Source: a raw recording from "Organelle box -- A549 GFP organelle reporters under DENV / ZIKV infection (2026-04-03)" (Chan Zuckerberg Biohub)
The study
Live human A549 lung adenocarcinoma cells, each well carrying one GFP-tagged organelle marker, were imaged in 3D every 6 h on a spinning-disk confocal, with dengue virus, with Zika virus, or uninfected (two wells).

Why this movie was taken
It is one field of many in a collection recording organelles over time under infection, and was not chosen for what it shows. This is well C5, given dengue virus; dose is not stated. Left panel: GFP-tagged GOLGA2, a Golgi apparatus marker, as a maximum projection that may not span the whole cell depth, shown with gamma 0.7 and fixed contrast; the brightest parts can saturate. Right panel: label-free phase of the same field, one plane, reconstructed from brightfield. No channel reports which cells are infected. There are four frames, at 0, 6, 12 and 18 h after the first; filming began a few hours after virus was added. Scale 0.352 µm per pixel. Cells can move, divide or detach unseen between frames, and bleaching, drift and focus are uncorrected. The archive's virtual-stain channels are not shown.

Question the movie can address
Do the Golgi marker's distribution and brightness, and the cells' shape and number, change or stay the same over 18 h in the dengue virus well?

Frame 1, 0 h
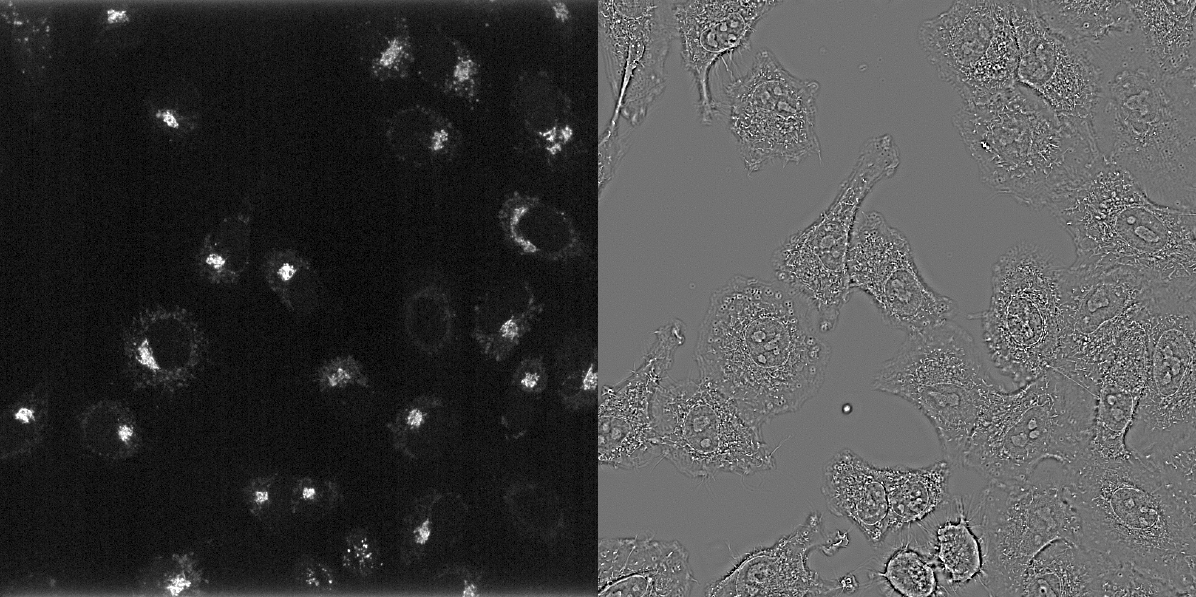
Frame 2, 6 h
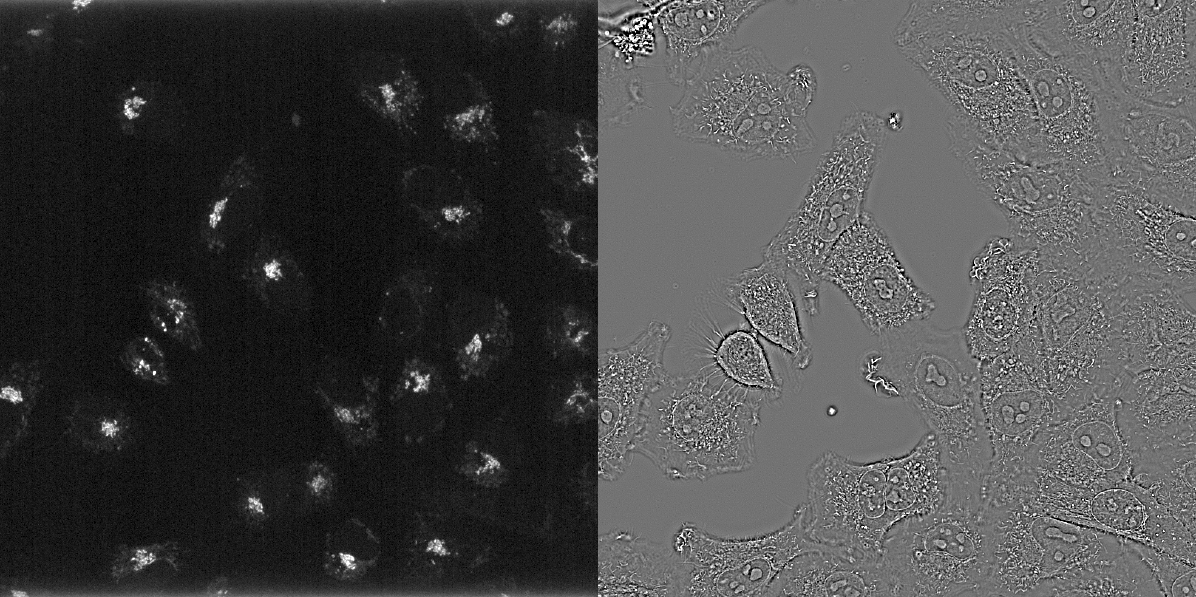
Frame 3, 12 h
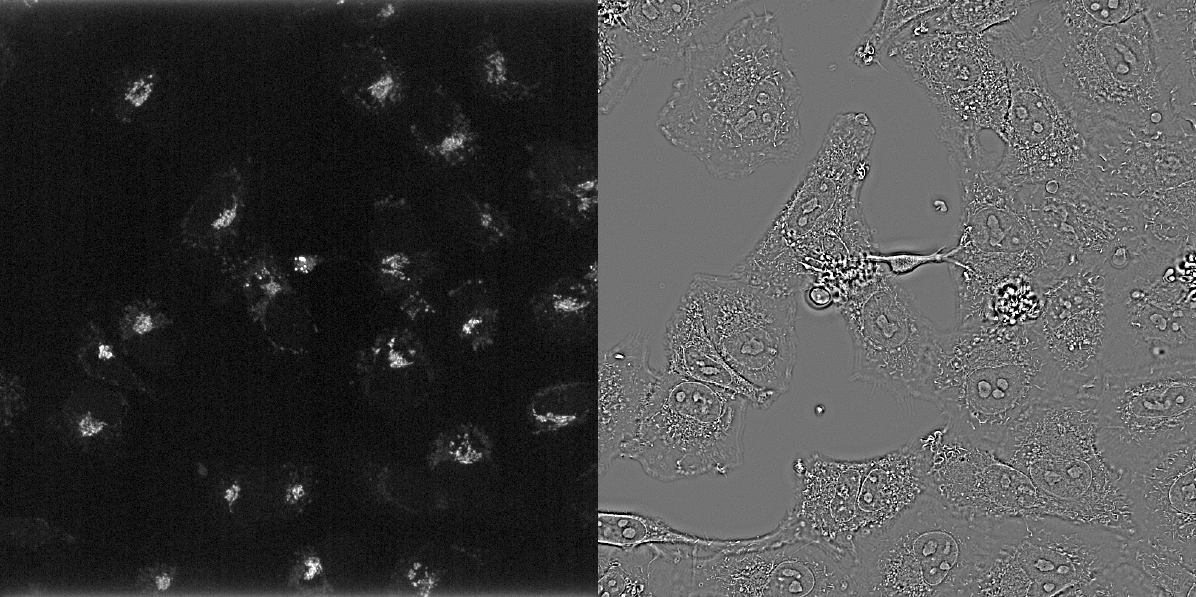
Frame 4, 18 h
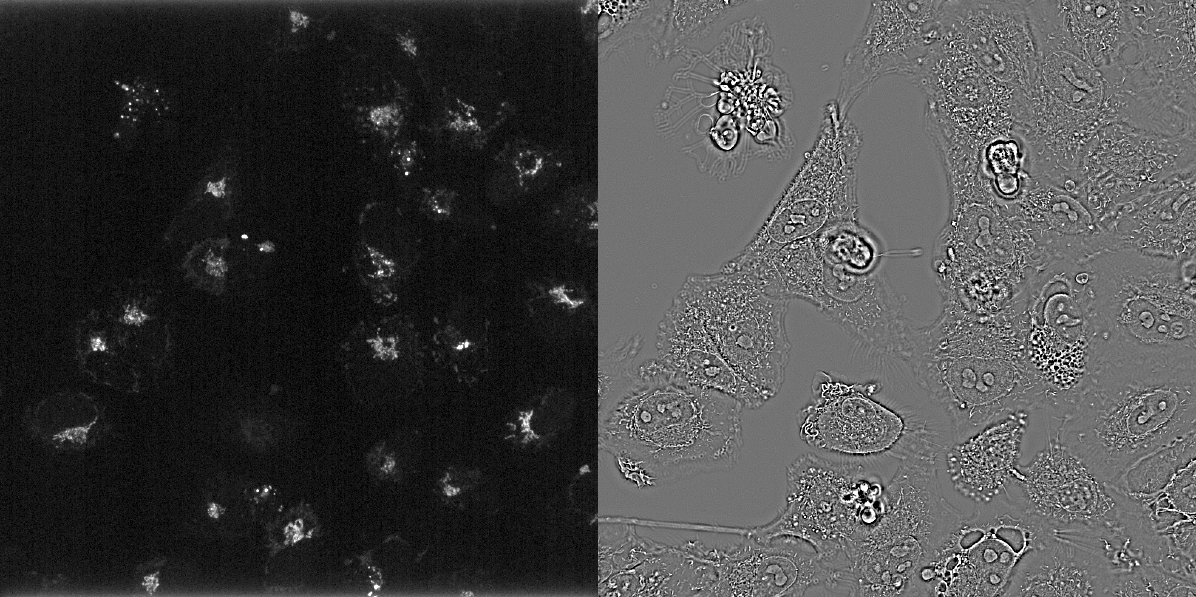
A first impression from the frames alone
One trackable cell shows spreading and Golgi loosening before it collapses into blebs. Seen: this cell has no close neighbours, so its identity is fairly secure. From 0 to 12 h its flat footprint grows clearly. Its GOLGA2 goes from a small bright compact cluster, to a broader one, to a looser and dimmer one. By 18 h it is a heap of blebs among retraction fibres with separate puncta. Known: adherent apoptotic cells round up and bleb, and caspases cut several golgins. Inference: the ribbon loosened while the cell was still flat and well attached, so part of the Golgi change may come before the execution phase. Flattening alone could also widen a projected Golgi, so shape and Golgi change are coupled here.

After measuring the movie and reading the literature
Golgi loosens before one cell collapses into blebs
In one well given dengue virus, a single isolated cell doubled its footprint while its Golgi spread into a looser network and then collapsed into blebs; wider Golgis also became more common among the other cells of that well (22 of 43 at 12 h, against 9 of 68 in uninfected fields), so the loosening is not special to this dying cell and its cause is untested.

Not testable here: which cells are infected, when caspases act, and whether a second DENV well behaves the same. Cause and mechanism are therefore inferred.

Seen, in one cell: the cell at upper left is the same throughout, by three matching nucleoli to 12 h and by retraction fibres at 18 h that overlap the 12 h outline (IoU 0.88). Its footprint doubles from 951 to 1909 µm². Its Golgi radius goes from 2.4 to 3.0 to 3.6 µm, then about 19 scattered pieces at 7.0 µm amid blebs. Up to 12 h its total Golgi signal is unchanged (18.9k, 19.9k, 18.8k), so it is dimmer per pixel because it is spread out; the total falls to 12.2k at the collapse. Simulated defocus of the 0 h Golgi reaches only 2.8 µm.

Is this a prelude to death? The evidence points to something more general. Among flat cells, Golgis wider than 3 µm number 10/40, 17/42, 22/43 and 16/42 at 0, 6, 12 and 18 h in three fields of the DENV well, against 9/47, 7/54, 9/68 and 9/82 in three uninfected fields from two wells. This cell is only 13th of 19 in its field at 12 h. An isolated cell in another DENV field loosened and was still flat at 18 h. Loosening is thus no mark of imminent death.

Density is a real concern, since controls fill in and DENV fields stay sparse. Matched for neighbour distance, the 12 h difference stays large (3.23 vs 2.37 µm); matched for local empty space it shrinks to borderline (2.70 vs 2.38, p 0.052). These p values pool cells from one DENV well. The effect is weakest in DENV8 and partly falls back by 18 h.

For this single cell, spreading cannot be separated from ribbon loosening: doubled area predicts a 1.4-fold wider Golgi and 1.5-fold was seen, and a maximum projection cannot tell the two apart. Well-spread uninfected cells reached 2.8-4.1 µm, though as dense bars; the widest was followed in place by a mitotic-looking cell, fitting cell-cycle extension. Conserved signal does not generalise: another loosening cell lost more than half its thresholded signal, and medians fell in both groups.

Dengue and Zika are already reported to disperse GM130-labelled Golgi in other, fixed cells at 48 h, and apoptotic Golgi scattering is established. The record reports no result. What remains is a live order of events in one A549 cell, a new case of a known kind.

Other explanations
1. Spreading alone widens the projected Golgi (about 25% as sole cause for this cell; likely contributes). For: footprint x2.0 and Rg x1.5, near the root-2 scaling of simple stretching. Two well-spread uninfected cells (about 1860-1900 µm², the left one cut by the frame edge) had Rg 2.8 and 4.1 µm. Against: those are dense bars (mean level about 33) beside the nucleus, not an open mesh (26.5). At population level, Rg does not follow local empty space in DENV at 6-18 h (Spearman 0.00, 0.03, 0.09) and only weakly in controls (0.14, 0.28, 0.23). Per-cell footprints were not measured across the population, so this is not excluded.
2. Cell-cycle extension of the Golgi (PMC7290758) (about 8%). For: the uninfected cell with the 4.1 µm bar was replaced in place by a metaphase-like rounded cell 6 h later. Against: controls, which keep filling the field, show no rise; the end state here is blebs. A virus-induced cell-cycle delay was not tested.
3. Caspase activity already at 12 h (about 5% for the 12 h state; likely for 18 h puncta). Against: flat cell with visible nucleus and nucleoli. Untestable here.
4. Cell replacement: <3%.
5. Focus, projection, saturation: <3% as sole cause. Blurring the 0 h Golgi by sigma 1-4 px raises Rg from 2.33 only to 2.77 µm, short of 3.6. Saturation at 0 h is 19 pixels. A maximum projection hides height, so it could make a flattened Golgi look wider; this is rival 1.

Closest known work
Nearest: PMC8648732 (opened passages): DENV and ZIKV infection expands/disperses GM130-stained Golgi in BHK-21, Vero E6 and mosquito cells (MOI 3, fixed 48 hpi); NS1 alone is enough. Same: marker protein, virus, loosening. Differs: fixed, other cells, later, no order relative to death. It also reports raised GOLGA2 mRNA at 24 hpi; here Golgi marker signal does not rise. What is left as new: a live A549 order in one cell.
PMC7290758 (opened passages): RPE1, Golgi compact in G1 and extended in S/G2. Same: Golgi extension in live flat cells. Differs: uninfected, no death; a rival.
PMC6992570 (not opened; abstract opening, a check, and as cited): HSV-1, GM130 loss, Golgi fragmentation, endothelial apoptosis. Same proposed order; other virus and cells.
PMC6616279 (opened passages): review of Golgi ribbon loss; no viral live sequence in the passages returned.
PMC3966871 (opened passages): DENV-2 A549 proteome, TGOLN2 and GOLM1 decreased; no Golgi imaging in passages read.
PMC7925091 (not opened; abstract): hepatitis C virus triggers Golgi fragmentation.
Caspase cleavage of golgins is established knowledge; my searches did not surface the primary papers.

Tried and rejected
'Golgi opens with marker conserved' as a general claim: rejected. The DENV8 comparison cell's thresholded signal fell from 7740 to 3152, and median Golgi signal fell in both groups, DENV 11031 to 5825 and uninfected 9922 to 6621; bleaching, or falling below threshold, is not excluded.
'Loosening predicts death': not supported; the focal cell ranks 13th of 19 in its field and fates were not tracked.
Automatic footprint segmentation merged neighbours, so outlines were hand drawn. DENV8 comparison outlines fitted poorly and are not used. Dying-cell filter at phase SD 22 removed everything; rerun at 65, which removes the focal cell at 18 h (SD 86). A DENV1 cell rose 1.8 to 4.3 µm by 12 h but is unidentified at 18 h. Tracking all cells over 6 h gaps was judged unsafe and not done. Fall in total at 18 h may partly be signal leaving the projected depth as blebs rise.

